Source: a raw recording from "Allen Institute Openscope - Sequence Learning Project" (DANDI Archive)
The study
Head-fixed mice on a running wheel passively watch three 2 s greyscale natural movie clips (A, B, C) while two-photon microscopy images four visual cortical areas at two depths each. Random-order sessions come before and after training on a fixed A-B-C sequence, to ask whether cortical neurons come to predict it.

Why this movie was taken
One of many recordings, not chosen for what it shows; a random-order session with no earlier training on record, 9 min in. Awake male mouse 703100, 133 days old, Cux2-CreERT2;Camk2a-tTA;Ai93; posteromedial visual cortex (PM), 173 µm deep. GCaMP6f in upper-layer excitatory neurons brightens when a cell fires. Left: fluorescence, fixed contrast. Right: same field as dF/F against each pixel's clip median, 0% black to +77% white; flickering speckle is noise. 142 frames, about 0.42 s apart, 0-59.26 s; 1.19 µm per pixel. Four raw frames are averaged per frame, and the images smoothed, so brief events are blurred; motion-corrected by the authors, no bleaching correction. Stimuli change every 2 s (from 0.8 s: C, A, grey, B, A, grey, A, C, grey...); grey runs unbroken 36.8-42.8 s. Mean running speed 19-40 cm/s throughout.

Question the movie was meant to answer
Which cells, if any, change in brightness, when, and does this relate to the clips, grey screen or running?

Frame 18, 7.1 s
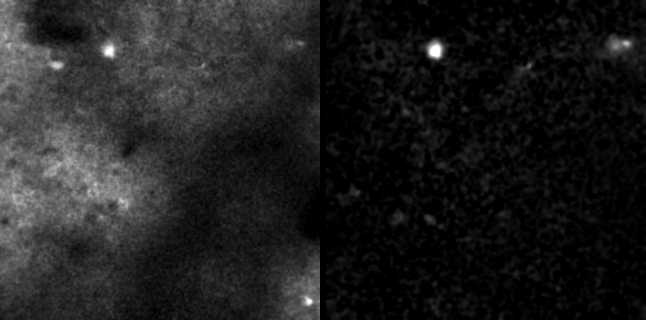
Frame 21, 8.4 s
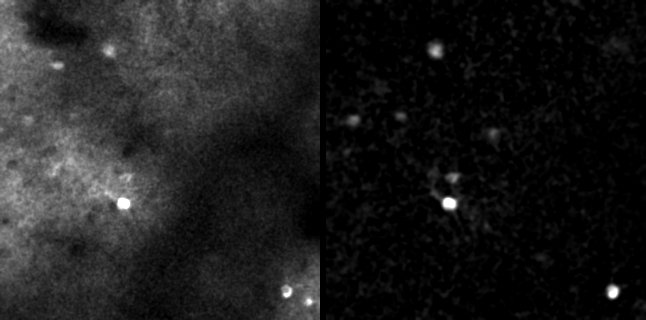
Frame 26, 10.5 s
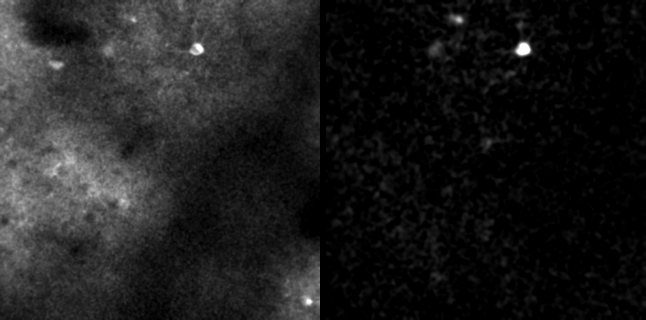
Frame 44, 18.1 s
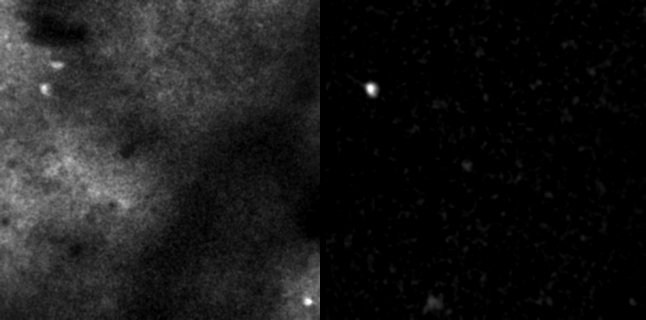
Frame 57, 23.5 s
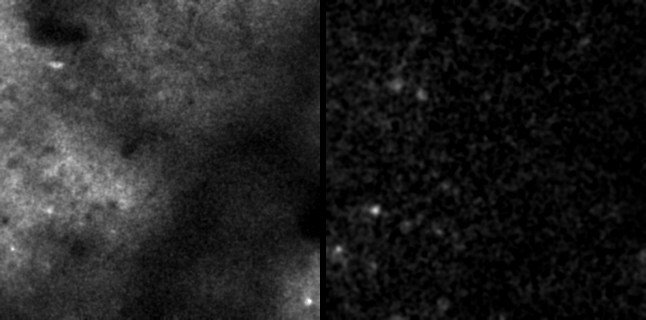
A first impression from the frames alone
A grey-active neuron may remember the previous clip: it fires in grey after A, but rarely after C. The notes leave unexplained why this cell skips several grey screens. Sorting grey screens by the clip before them may explain it. Four followed A (from 4.8, 10.8, 44.8, 50.8 s), and the cell began a bout in each, at 5.9, 12.2, 46.7 and about 52 s, roughly 1.1-1.9 s after A ended. Four followed C (from 16.8, 24.8, 36.8, 56.8 s), and it fired clearly only in the long one, from 37.0 s. It is dark at 18.1-18.5, 25.2 and 57.2-57.6 s. No grey followed B. A delayed response to A's offset, or release from A-specific suppression, would mean the blank-screen state carries the identity of the last clip. Caveats: the split was chosen after seeing the data, 4/4 against 1/4 is weak, the 46.7 s bout straddles C onset, the ~52 s bout is modest, and its repeated firing in the 6 s grey needs another explanation.

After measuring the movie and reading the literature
Blank-screen cell; memory of last clip unproven
One mouse visual-cortex neuron fires almost only when the screen goes blank; in this minute it did so after all four blanks that followed clip A but clearly after only one of four that followed clip C, a difference small enough to be chance.

The tests that would settle the memory claim, the whole session and a shuffle within time blocks, could not be run on one minute of movie; the correction for many cells came out against it.

In the posteromedial cortex of a running, untrained mouse, one crescent-shaped neuron fires when the screen goes grey. This is solid: 22 of 25 strongly active frames fall in grey and three in the clip just after it. The preference passes correction over 80 spots, even with the long grey removed (family-wise p=0.014). The field does not shift or dim, and the cell keeps its shape.

The first reader's sorting is right as a description. After A, 4 of 4 greys evoke a bout of +34 to +71%, rising 1.2-1.65 s after the clip ends. After C, 1 of 4 clearly does, and one more gives a doubtful +15%. But that one C case was already at +62% in its first frame, and the cell fired again, harder, two seconds into unbroken grey. When A gives way to another clip the cell stays silent, 0 of 4, so A's ending alone does not drive it; grey is required.

Whether the grey response depends on the last clip cannot be told. The one-sided exact p is 0.07, and 0.29 after allowing for 80 spots, where an ideal A-only cell would have passed. The two complete misses lie in a 23 s stretch with no after-A grey, although the other cells were not quieter then. The three weak greys followed A,C and the strong one B,C, so time, one-back and two-back history are confounded.

Misses look ordinary for such cells. A second grey cell nearby also answers five of eight, split 2 of 4 after A and 3 of 4 after C. Its probable match ten days later answers four of five; that miss followed C, as did the one in the grey spots of another movie, weakly favouring the claim. Population activity does not group by last clip in any testable movie, but this test would overlook one or two cells. Running at 3 s resolution shows no relation. Averaging four raw frames blurs latency and may hide brief firing after C; it could not make the bouts after A.

I favour a late, unreliable grey-preferring neuron; the mechanism is untested. Grey-responsive cells, and slow drift that mimics context, are reported in mouse V1 (PMC10849505), and image traces of several hundred ms in cat V1 (PMC2785877). No paper from this dataset was found.

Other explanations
1. Previous-clip dependence of the grey response, about 15%. For: 4/4 against 1/4; after-A latencies 1.2-1.65 s; in time-adjacent pairs A beats C in 10.8/16.8 (34 v 2%) and 50.8/56.8 (71 v 15%). Against: the pair 36.8 C/44.8 A goes the other way over 0-2 s (62 v 49%), about equal from 0.5 s (47 v 49%); not significant after correction; bouts re-ignite inside unbroken grey. A plain A-offset response is refuted as stated: 0 of 4 A-to-clip switches respond. A-specific release in grey survives but does not explain 36.8-42.8 s.
2. Slow state or gain change, about 30% (sub-case of the best explanation, not added). For: both complete failures fall in one 23 s silent stretch without an after-A grey. Against: the other spots are about as active then (9.1 against 9.9 active frames per s, 57 of 80 spots active), so it would have to be specific to this cell.
3. Two-back history or C repetition, about 10%: A,C-grey weak three times, B,C-grey strong once; confounded with time.
4. Running or other behaviour, about 8%: running at 3 s resolution shows no relation (Spearman -0.18, p=0.63, 10 greys). Eyes and pupil unavailable.
5. Motion, bleaching, neuropil or display artefact, about 2%. Four-frame averaging and smoothing blur latency to about 0.4 s and can hide brief firing; the dF/F panel's clip median and fixed contrast were not relied on for the split, measured on the left panel. They could make a weak C response look absent, but not create bouts of 34-71%.

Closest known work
PMC10849505 (opened), the nearest: two-photon L2/3 mouse V1, grating sequences with 800 ms grey. Same: grey-responsive cells, a subpopulation active about 300 ms into grey and others ramping late in grey, already at baseline; sequence context was decodable even in grey periods, which led the authors to slow within-session drift, the same kind of confound as here. Differs: V1, gratings, fixed sequences; in the passages read, single grey cells are not sorted by last stimulus.
PMC2785877 (opened): cat V1 ensembles under anaesthesia keep information about a previous image for several hundred ms after offset. Differs: species, population code, faster than 1.2-1.65 s, not a blank-preferring cell.
PMC8699744 (not opened; abstract): macaque V1 activity persisting after offset as iconic memory.
Left as new: only the untested possibility of clip-dependent, late grey firing in a PM cell. Suppressed-by-contrast cells are established knowledge; searches 13, 19 and 23 returned no primary paper to cite.

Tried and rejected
Tests the claim needs and could not get: the whole session; a time-blocked shuffle (only a few adjacent A/C grey pairs exist); greys after B (none in this clip); retest of the same cell (silent in the day-143 movie; field registers at (-19,+2) px, r about 0.6).
Run: previous-clip effect in other cells, 0 of 17 spots active in two or more greys at p<=0.03, target p=0.057. Population grouping by previous clip null in main, other2, other3, other4 and other5 (p=0.38-0.70); injections show main detects four or more strong cells, not two. Running and drift and repeated frames rejected. A 13% single frame at 18.9 s did not hold up in the larger smoothed region (z at or below 1.2) and was treated as noise. One window and statistic (0.8-2.2 s, maximum) reaches the smallest possible p, 0.029; others do not, so it was not relied on. A general quiet period as the cause of the misses was tested and is not supported.

